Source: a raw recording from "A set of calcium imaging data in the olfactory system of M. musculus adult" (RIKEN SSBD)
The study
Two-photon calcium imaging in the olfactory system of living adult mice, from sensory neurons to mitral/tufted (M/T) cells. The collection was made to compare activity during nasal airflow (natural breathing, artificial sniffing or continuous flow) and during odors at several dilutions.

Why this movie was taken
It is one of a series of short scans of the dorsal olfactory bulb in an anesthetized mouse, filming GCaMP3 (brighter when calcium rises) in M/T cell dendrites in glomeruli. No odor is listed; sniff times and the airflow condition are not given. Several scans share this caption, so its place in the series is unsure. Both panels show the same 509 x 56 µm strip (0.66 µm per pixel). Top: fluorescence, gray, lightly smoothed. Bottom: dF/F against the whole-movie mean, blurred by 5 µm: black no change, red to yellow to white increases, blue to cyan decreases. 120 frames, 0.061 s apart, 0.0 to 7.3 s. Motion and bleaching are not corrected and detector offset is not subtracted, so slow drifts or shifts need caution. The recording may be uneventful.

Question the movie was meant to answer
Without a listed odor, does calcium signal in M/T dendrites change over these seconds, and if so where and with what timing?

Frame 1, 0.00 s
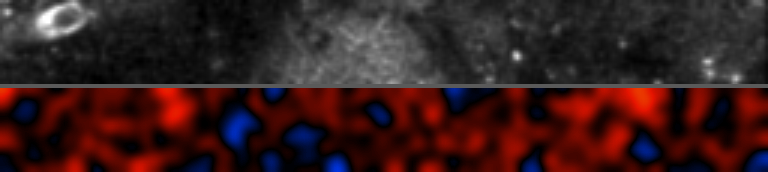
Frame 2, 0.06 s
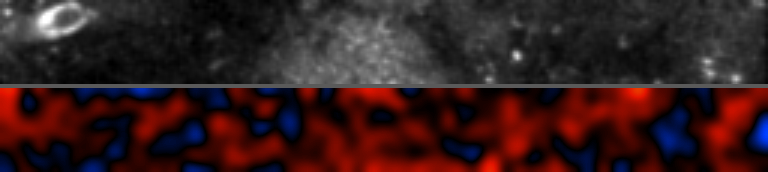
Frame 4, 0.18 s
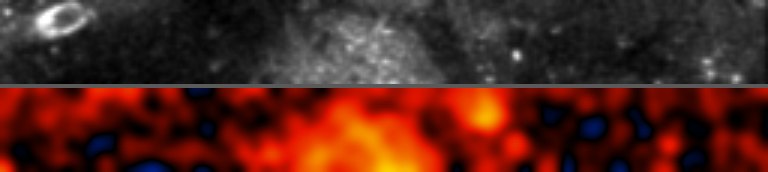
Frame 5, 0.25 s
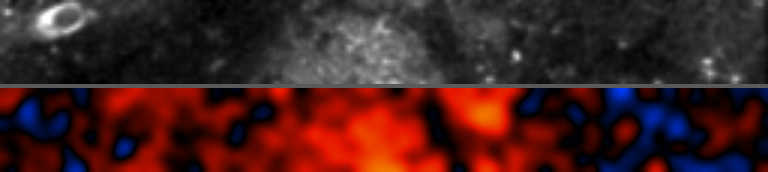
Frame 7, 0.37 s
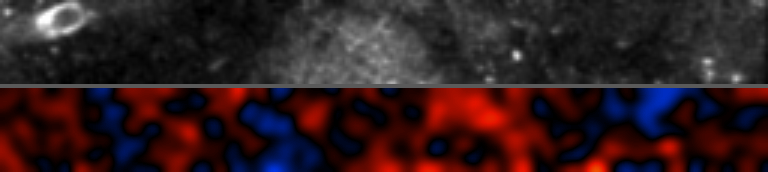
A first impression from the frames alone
One glomerulus pulses about 2.7 times per second with no listed odor. Dendrites in the mid-strip glomerulus rise and fall together about every 0.36 s for the whole movie, seen as repeated bands in the kymograph and as troughs outlined by the glomerulus (0.80, 4.36, 4.78, 6.26 s). The ring-shaped cell does not follow. Known work shows that some sensory neurons respond to airflow, so breath-paced glutamate volleys are the inferred cause. The bright glomerulus is also where a breathing-linked focus shift would be easiest to detect, so the cause stays open.

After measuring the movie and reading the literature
Resting smell-centre unit pulses with a breathing-like rhythm
In an anesthetized mouse with no odor listed, one unit of the brain's first smell centre brightens and dims about 2.7 times a second, in step with a tiny tissue wobble that is probably breathing, which is a known kind of activity.

No sniff trace, airflow control, calcium-insensitive channel or depth reading comes with these files, so the cause of the rhythm is inferred; the rhythm itself is measured.

A glomerulus gathers one type of smell neuron onto mitral and tufted cell dendrites. Here one pulses for the full 7.3 s at 2.74 Hz with amplitude 7% dF/F, tenfold above the off-frequency level. All 19 measurable rises are between 8 and 19%. The first reader's observation is right. The ring-shaped cell is flat, and an added 2% rhythm would have been seen. Of 45 unselected tiles, 12 pulse; a dim patch at upper left also pulses, at another phase.

It is not a sampling illusion: phase advances down the glomerulus by 1.83 degrees per scan line, close to the 2.16 or less expected and far from the alias at -10.7. The two other movies have the right sign but shallower slopes. Spatial blurring and division by one mean cannot make a rhythm in time.

Is it focus? Three of three distant structures shift sideways at 2.74 Hz by at most 0.1 um, locked to the glomerulus with values 0.92 to 0.98. This supports breathing as the pace-maker. It also keeps motion in play, yet the shift is too small to give 7%, and these structures' brightness is not significantly locked, one punctum being just above its noise level. In movie 52 sharp borders divide neighbours that pulse from neighbours that do not. Phase helps less than I first argued: 11 of 12 tiles here and 12 of 12 in movie 52 share nearly one phase, and only movie 61 spreads widely. The sideways shift is also less clear in movies 52 and 61. Depth motion therefore stays possible at about 6%.

The best account is breath-locked calcium in the dendrites, about 90%. It repeats in 2 of 2 other testable movies, of unknown number of animals. Airflow force against ambient odor, and glutamate, are untested.

The result is ordinary. Baseline sniff-locking is measured under anesthesia in sensory terminals and in mitral and tufted cells, with a 412 ms sniff interval (PMC7378796). Glomerular-layer signals follow respiration too (PMC3610170). The likely source, Iwata and colleagues 2017, could not be opened; a later paper summarises it as showing sniff-driven, glomerulus-specific oscillation (PMC12506969). The record says strips were scanned to follow single sniff cycles, so the movie probably shows what it was made to show.

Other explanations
1. Breathing-linked focus or lateral motion makes the pulses (about 6%). For: tissue does move at 2.74 Hz, in tight lock; axial motion unmeasured; phases mostly uniform. Against: measured lateral shift times the brightness gradient predicts under 0.1%, not 7% (inference); gain is 0.64% in soma and 1.3-1.4% in puncta against 9.5% in the glomerulus; neighbouring bright glomeruli in movie 52 differ sharply, 7.7% and 0.4%; a 59-degree patch in main and a 56-degree neighbour in movie 52 (CI 17-78) do not fit one in-phase or opposite shift.
2. Hemodynamics (about 1%): glomerulus-specific and away from the likely heart rhythm.
3. Central rhythm entrained to breathing without nasal input (about 3%): not excluded.
4. Ambient odor in inhaled air instead of airflow force: also breath-locked, a rival only to the cause; undecided.
5. Aliasing of a faster signal: rejected in main by scan-line phase.

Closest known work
Nearest: PMC7378796 (opened). Two-photon GCaMP6f, anesthetized mice, measured airflow: baseline sniff-locking in 90-100% of sensory-terminal glomeruli, 67.5% of tufted and 17.8% of mitral cells. Same: baseline rhythm, anesthesia, bulb. Differs: GCaMP6f, cells and sensory terminals rather than M/T tufts in glomeruli. Nothing biological is left as new.
PMC3610170 (opened): GCaMP2 M/T signals follow respiration; sniff bursts raise them even in clean air (awake); authors argue against hemodynamics and movement.
PMC12506969 (opened): cites Iwata 2017 for sniff-driven glomerulus-specific oscillation; itself images inhibitory neurons.
PMC13116878 (opened): nostril plug lowers basal glomerular activity; awake, slow ratio measure.
PMC10904487 (opened): review of respiration phase-coherent firing of bulb neurons.
PMC6597857 and PMC3027679: abstracts only.

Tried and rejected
Aliasing; lateral motion as the cause; whole-field flicker (ring cell and right glomerulus flat, 33 of 45 tiles below threshold); repeated frames or saturation. Display: 'lightly smoothed' and 5 um blur act in space and cannot make a rhythm in time; dF/F uses one whole-movie mean, so no periodic scaling. My numbers come from the gray panel with gamma 0.8 undone; offset is not subtracted, so percentages are approximate. A test for temporal filtering by pixel noise gave no value in main and movie 52 (nan) and is inconclusive. First-second decline was not pursued: bleaching and a strong first response cannot be separated. Faint 2.74 Hz in dark tissue beside the glomerulus (under 8% of its absolute amplitude, or 12% in the mid dark gap) was taken as out-of-focus neuropil, an inference.

